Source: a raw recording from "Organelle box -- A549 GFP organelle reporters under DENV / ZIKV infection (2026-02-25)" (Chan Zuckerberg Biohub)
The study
Live A549 human lung adenocarcinoma cells, with one GFP-tagged organelle marker per well (EDC4, MAP1LC3B, NCLN, ATP1B3 or GOLGA2), were imaged in 3D every 6 h on a spinning-disk confocal in two uninfected wells, a Dengue-virus well and a Zika-virus well. The collection allows organelles and cell state to be compared across these conditions.

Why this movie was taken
It is one field of an uninfected control well (B5) for the Golgi marker; 16 control, 9 Dengue and 9 Zika fields were filmed with it. Left: GFP-tagged GOLGA2 (Golgi apparatus), a maximum projection that may not span the cells' whole depth, at gamma 0.7 with fixed contrast; the brightest parts can saturate. Right: label-free phase reconstructed from brightfield, one plane. Scale 0.352 µm per pixel. Four frames, at 0, 6, 12 and 18 h after the first; cells can move, divide or detach unseen in between. Only a minority of cells on this plate appear to carry the tag. No virus was added to this well. Bleaching, drift and focus are uncorrected. Fields of one well may overlap and are not independent replicates.

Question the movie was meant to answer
Without infection, how do the GOLGA2 signal and the cells' shape, number and arrangement compare across 18 h?

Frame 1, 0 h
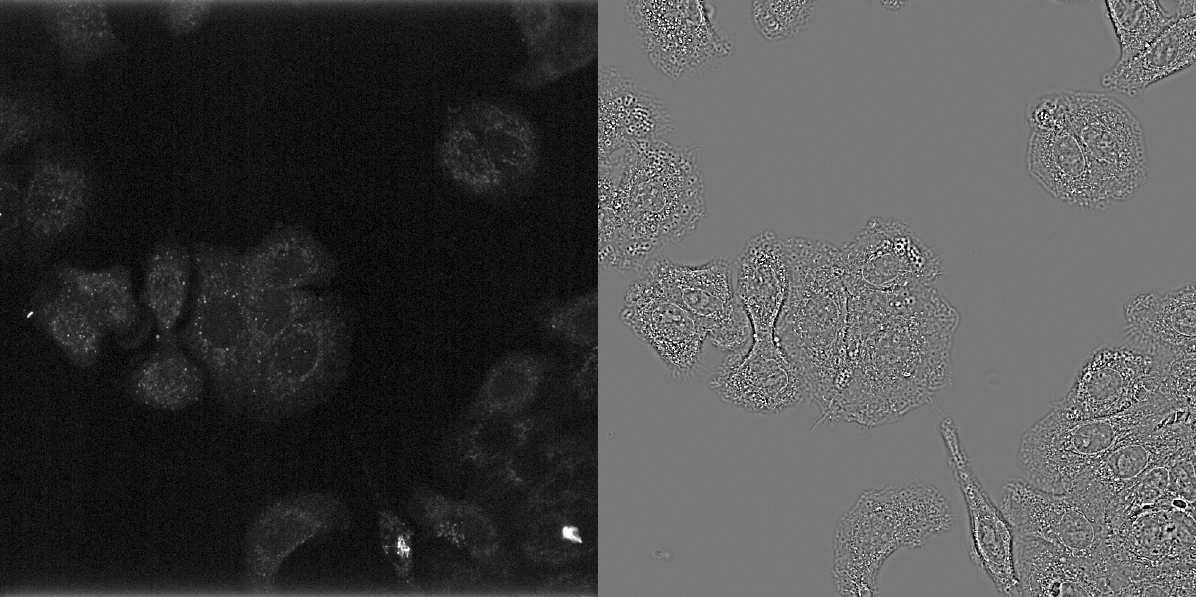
These are A549 cells, a lung adenocarcinoma line that grows as an adherent epithelial sheet, and the marker is GOLGA2 (GM130), a matrix protein on the cis face of the Golgi. From other work, GOLGA2 helps tether vesicles arriving from the ER and maintain the Golgi ribbon, which microtubules and dynein normally hold beside the nucleus. The ribbon breaks up in mitosis and reforms at telophase [PMC8581157]. Dengue and Zika viruses remodel ER membranes and send new virions out through the Golgi, and in other cell lines they expand or disperse GM130 staining [PMC8648732], so this virus-free well shows how much Golgi and cell shape vary without infection.

At 0 h the cells are subconfluent, covering a little under half the field, and sit in islands with bare substrate between them, so there is room to migrate and divide. Two cells in the central island meet at a waist about 7 µm wide. Both are already flat, with a nucleus each, and the waist is broad for a late-division bridge, so they may simply be attached neighbours pulling apart; recent daughters remain possible. A slender, elongated cell near the dense island carries a bright, compact patch of GOLGA2 beside its nucleus, as expected for a juxtanuclear Golgi. A still brighter, saturated clump within that island coincides with dark spots in phase. Golgis in other control fields leave no such phase mark, so it is more likely an aggregate or debris. Most other cells show only faint haze, specks and perinuclear rims, like the cells without a bright Golgi in those fields, so this is probably autofluorescence of untagged cells and not a dispersed Golgi.

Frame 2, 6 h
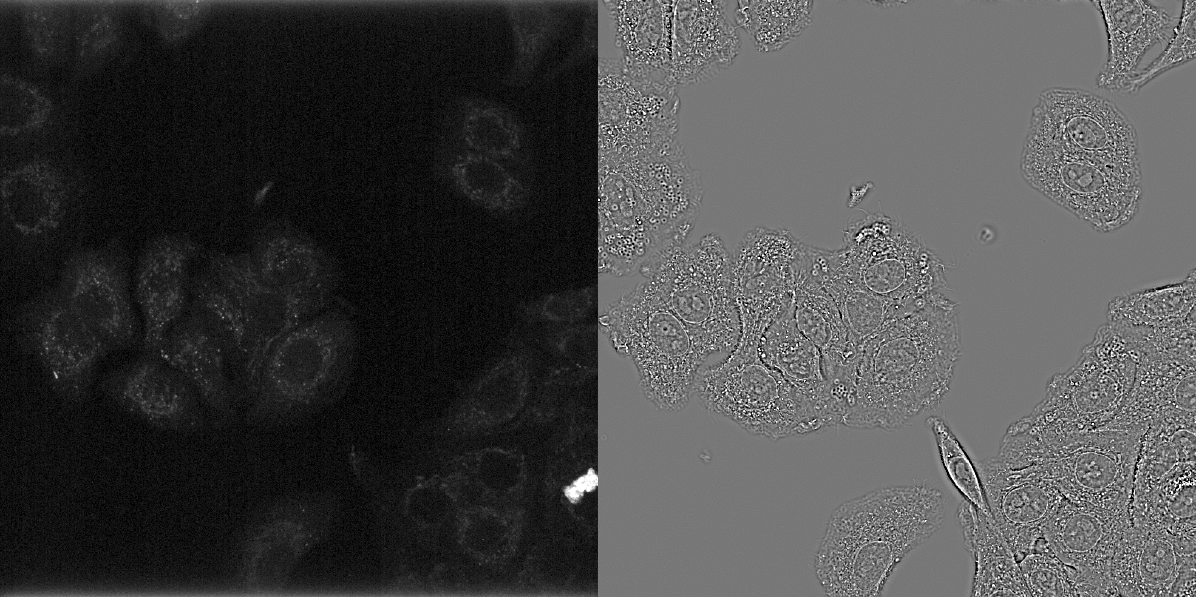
Without virus, the central island becomes more compact over these 6 h. Its left-hand pair has spread against the rest, and a thin lamella now overlaps the cells farther left, so those two groups are already in contact. The two lobes of the waisted pair have become broad and flat, but the waist itself is still there, about 8 µm wide. A cytokinetic furrow would be expected to narrow and be cut within this time (2 to 3 h in adherent fibroblasts, PMC5823655), so a lasting attachment between two spread neighbours now fits better than a division in progress. Two small, narrow cells lie beside the waist where one broader cell was; they are probably new daughters or cells squeezed inward. The isolated pair near the upper right has turned, so its nuclei now lie one above the other, showing that A549 cells rearrange without leaving each other.

Where the slender cell with the bright GOLGA2 patch stood, a shorter, thicker spindle now shows almost none. In other virus-free fields tagged cells, spindles included, keep a compact patch, so simple dispersal is an unlikely reason. The tagged cell may have crawled out of the field, or its Golgi may lie outside the projected depth. The bright clump in the dense island is larger, about 70 µm², and coincides with a coarse granular patch in phase beside a nucleus, which a Golgi would not give; an aggregate or debris on or in a cell is likely. Elsewhere the faint perinuclear signal persists, with fewer bright specks.

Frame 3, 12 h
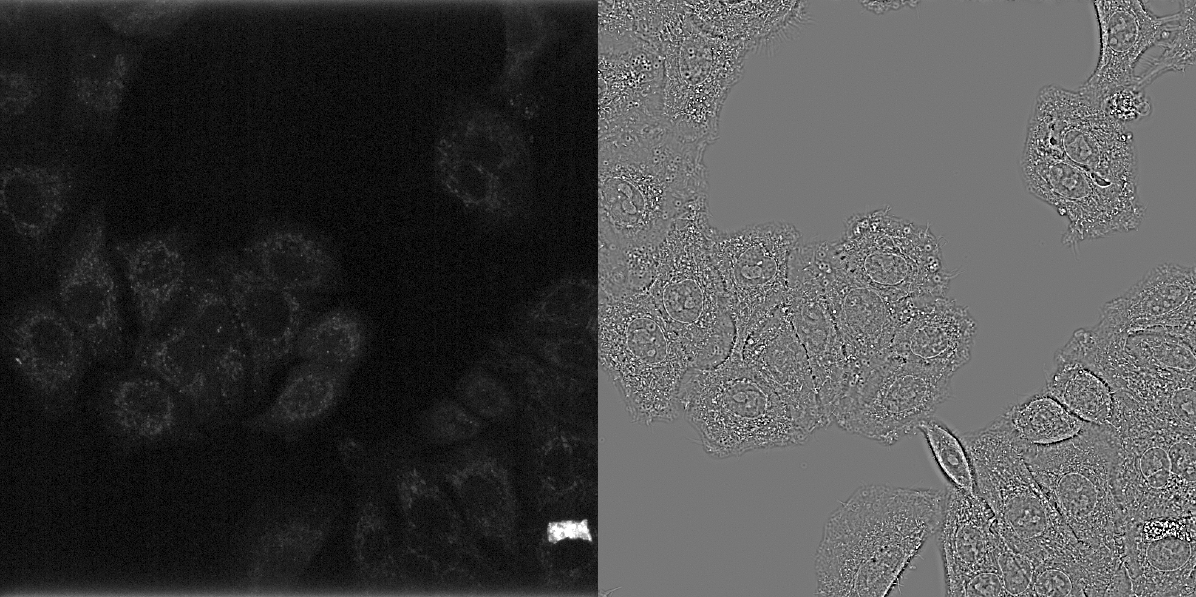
The uninfected sheet keeps growing and closing its gaps, now covering nearly 60% of the field. At the right edge of the central island, two smaller cells now occupy the place of one broad cell. At the edge of the dense island, two compact, smooth neighbours have likewise replaced a larger cell. Both pairs are probably new daughters, the second perhaps more recent because it is less spread, though no mitosis was caught. The central island's contact with the cells on its left has broadened into continuous sheet. The spindle, still with almost no GOLGA2 signal, now touches the central island's lower edge while its other end stays on the dense island, so it links the two. A granular body with a few fluorescent specks sits above the isolated pair, perhaps a rounded or dying cell.

The bright clump has become a sharp-edged block of about 80 µm², again matching a dense granular patch in phase and lying against a nucleus. That is two to five times the bright Golgi area usual in other control fields and too solid for a ribbon, so it is almost certainly an aggregate or fluorescent debris attached to or taken up by a cell. The probable daughters show only diffuse, faint signal, as expected of untagged cells, so Golgi reassembly cannot be judged.

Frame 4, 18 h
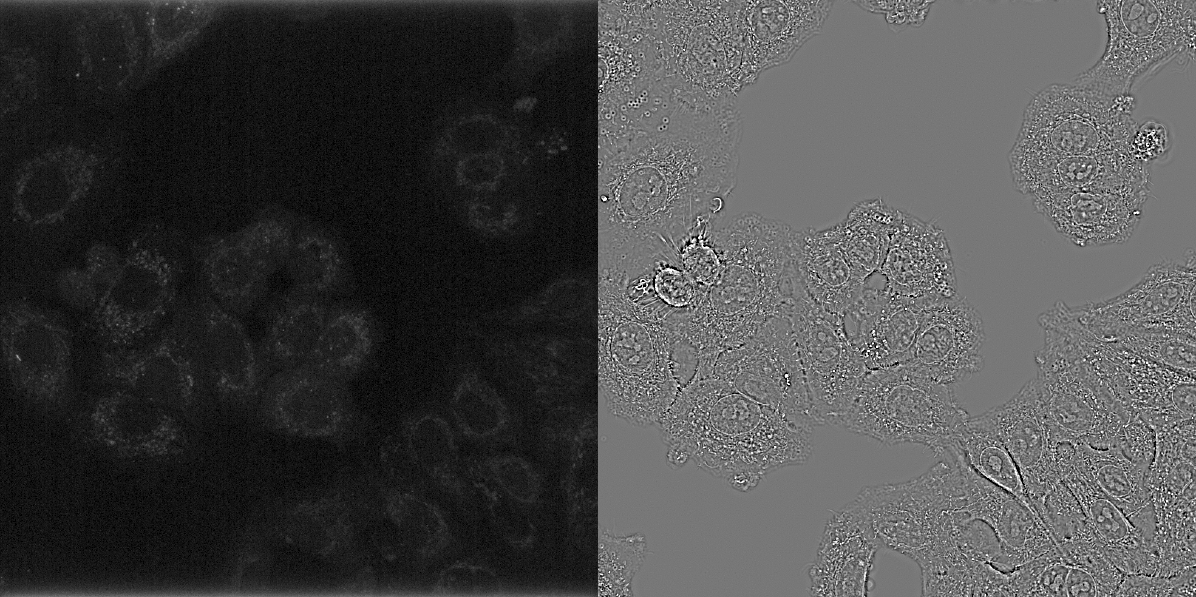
The uninfected cells keep dividing and migrating, and cover about two thirds of the field; the central island has now joined the dense island through its lower right cell. The compact pair at the dense island's edge has flattened into the sheet, supporting recent division followed by respreading. At the upper edge of the central island, three nuclei stand where one large cell was, so division, in-migration or both added cells there. The isolated pair has become three nucleated cells, two with smaller nuclei, probably because one divided, though a cell could have moved in. On the left of the central island, two rounded cells sit side by side with small blebs and thin fibres. Similar touching pairs with radiating fibres occur in other virus-free fields, and mitotic cells stay anchored by retraction fibres along which daughters respread [PMC7614879], so late mitotic daughters are the likelier reading; blebbing could also mean apoptosis. The granular body near the isolated group persists, consistent with a dying cell or debris.

The bright block is gone. It lay at the field's edge, so it may have been shed or carried out by its cell, and its loss says nothing more about its nature. Spread cells keep faint perinuclear rims but few bright specks. The rounded pair shows only haze, as untagged dividing pairs do elsewhere, whereas a tagged pair in another control field shows bright scattered Golgi fragments. This pair is therefore probably untagged, and this field documents cell growth and rearrangement better than Golgi behaviour.

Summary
Uninfected A549 cells act as a growing epithelial sheet: they adhere, crawl, divide and close the bare substrate between islands. Cell cover rose steadily from about 43% of the field at 0 h to about 65% at 18 h. At 0 h two cells in the central island met at a waist about 7 µm wide; at 6 h both had broadened but the waist remained, so it was more likely a lasting attachment than a late division. By 6 h the island was more compact and already touched the cells on its left. By 12 h smaller cell pairs had replaced single larger cells in two places, and a spindle linked the central and dense islands. By 18 h those islands had joined, the isolated pair had become three cells, three nuclei stood where one large cell had been at the central island's upper edge, and a rounded, blebbing pair had appeared. Division is the likely source of most new cells, but no earlier mitosis was caught and migration could contribute.

GOLGA2 normally marks the cis-Golgi beside the nucleus. Only the slender cell at 0 h showed a convincing bright patch. Other cells kept faint perinuclear rims, matching the apparently untagged cells of other control fields. The brightest object, gone by 18 h, matched a coarse granular mass in phase and was almost certainly an aggregate or debris.

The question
Partly answered. Cell arrangement is clear: uninfected cells stay mostly spread and attached, while cover and apparent cell number rise and the islands merge by 18 h. Shapes vary among broad, spindle, compact and rounded forms, so a few rounded or blebbing cells alone would not indicate infection. GOLGA2 is poorly answered, because almost no cell here appears tagged. Three other virus-free fields show what tagged cells do: they keep a compact, bright juxtanuclear Golgi at all four times, with scattered fragments in rounded cells. The patch missing here after 0 h is therefore more likely a cell that left, or a Golgi out of depth, than dispersal. The faint signal does change: bright specks per cell area fall about fivefold over 18 h, and two- to threefold in the other control fields, so bleaching, focus or flattening is a likelier cause than Golgi change. One field, without tracking, gives no division rate and cannot represent the well.

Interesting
1. The faint signal encircles many nuclei, clearest at 6 and 12 h, instead of forming one compact patch. In other control fields the same rims occur in cells lying beside brightly tagged ones, so autofluorescent organelles are the likelier source than a spread Golgi. Confidence is moderate; imaging untagged A549 cells and staining endogenous GOLGA2 would settle it.

2. Small openings lie inside the central island and among the lower cells at 18 h, even as islands merge. Cell rounding, contraction or incomplete closure of junctions could leave them. I am fairly sure of the openings, not of their cause; imaging every few minutes with E-cadherin and myosin markers would test this.

3. The rounded pair at 18 h carries blebs and thin fibres. The fibres are probably retraction fibres, left attached as cells round up, and similar pairs in other control fields favour late mitosis. Apoptosis remains possible; a DNA label with a caspase-3 reporter would distinguish them, and the same test would suit the granular body by the isolated group.

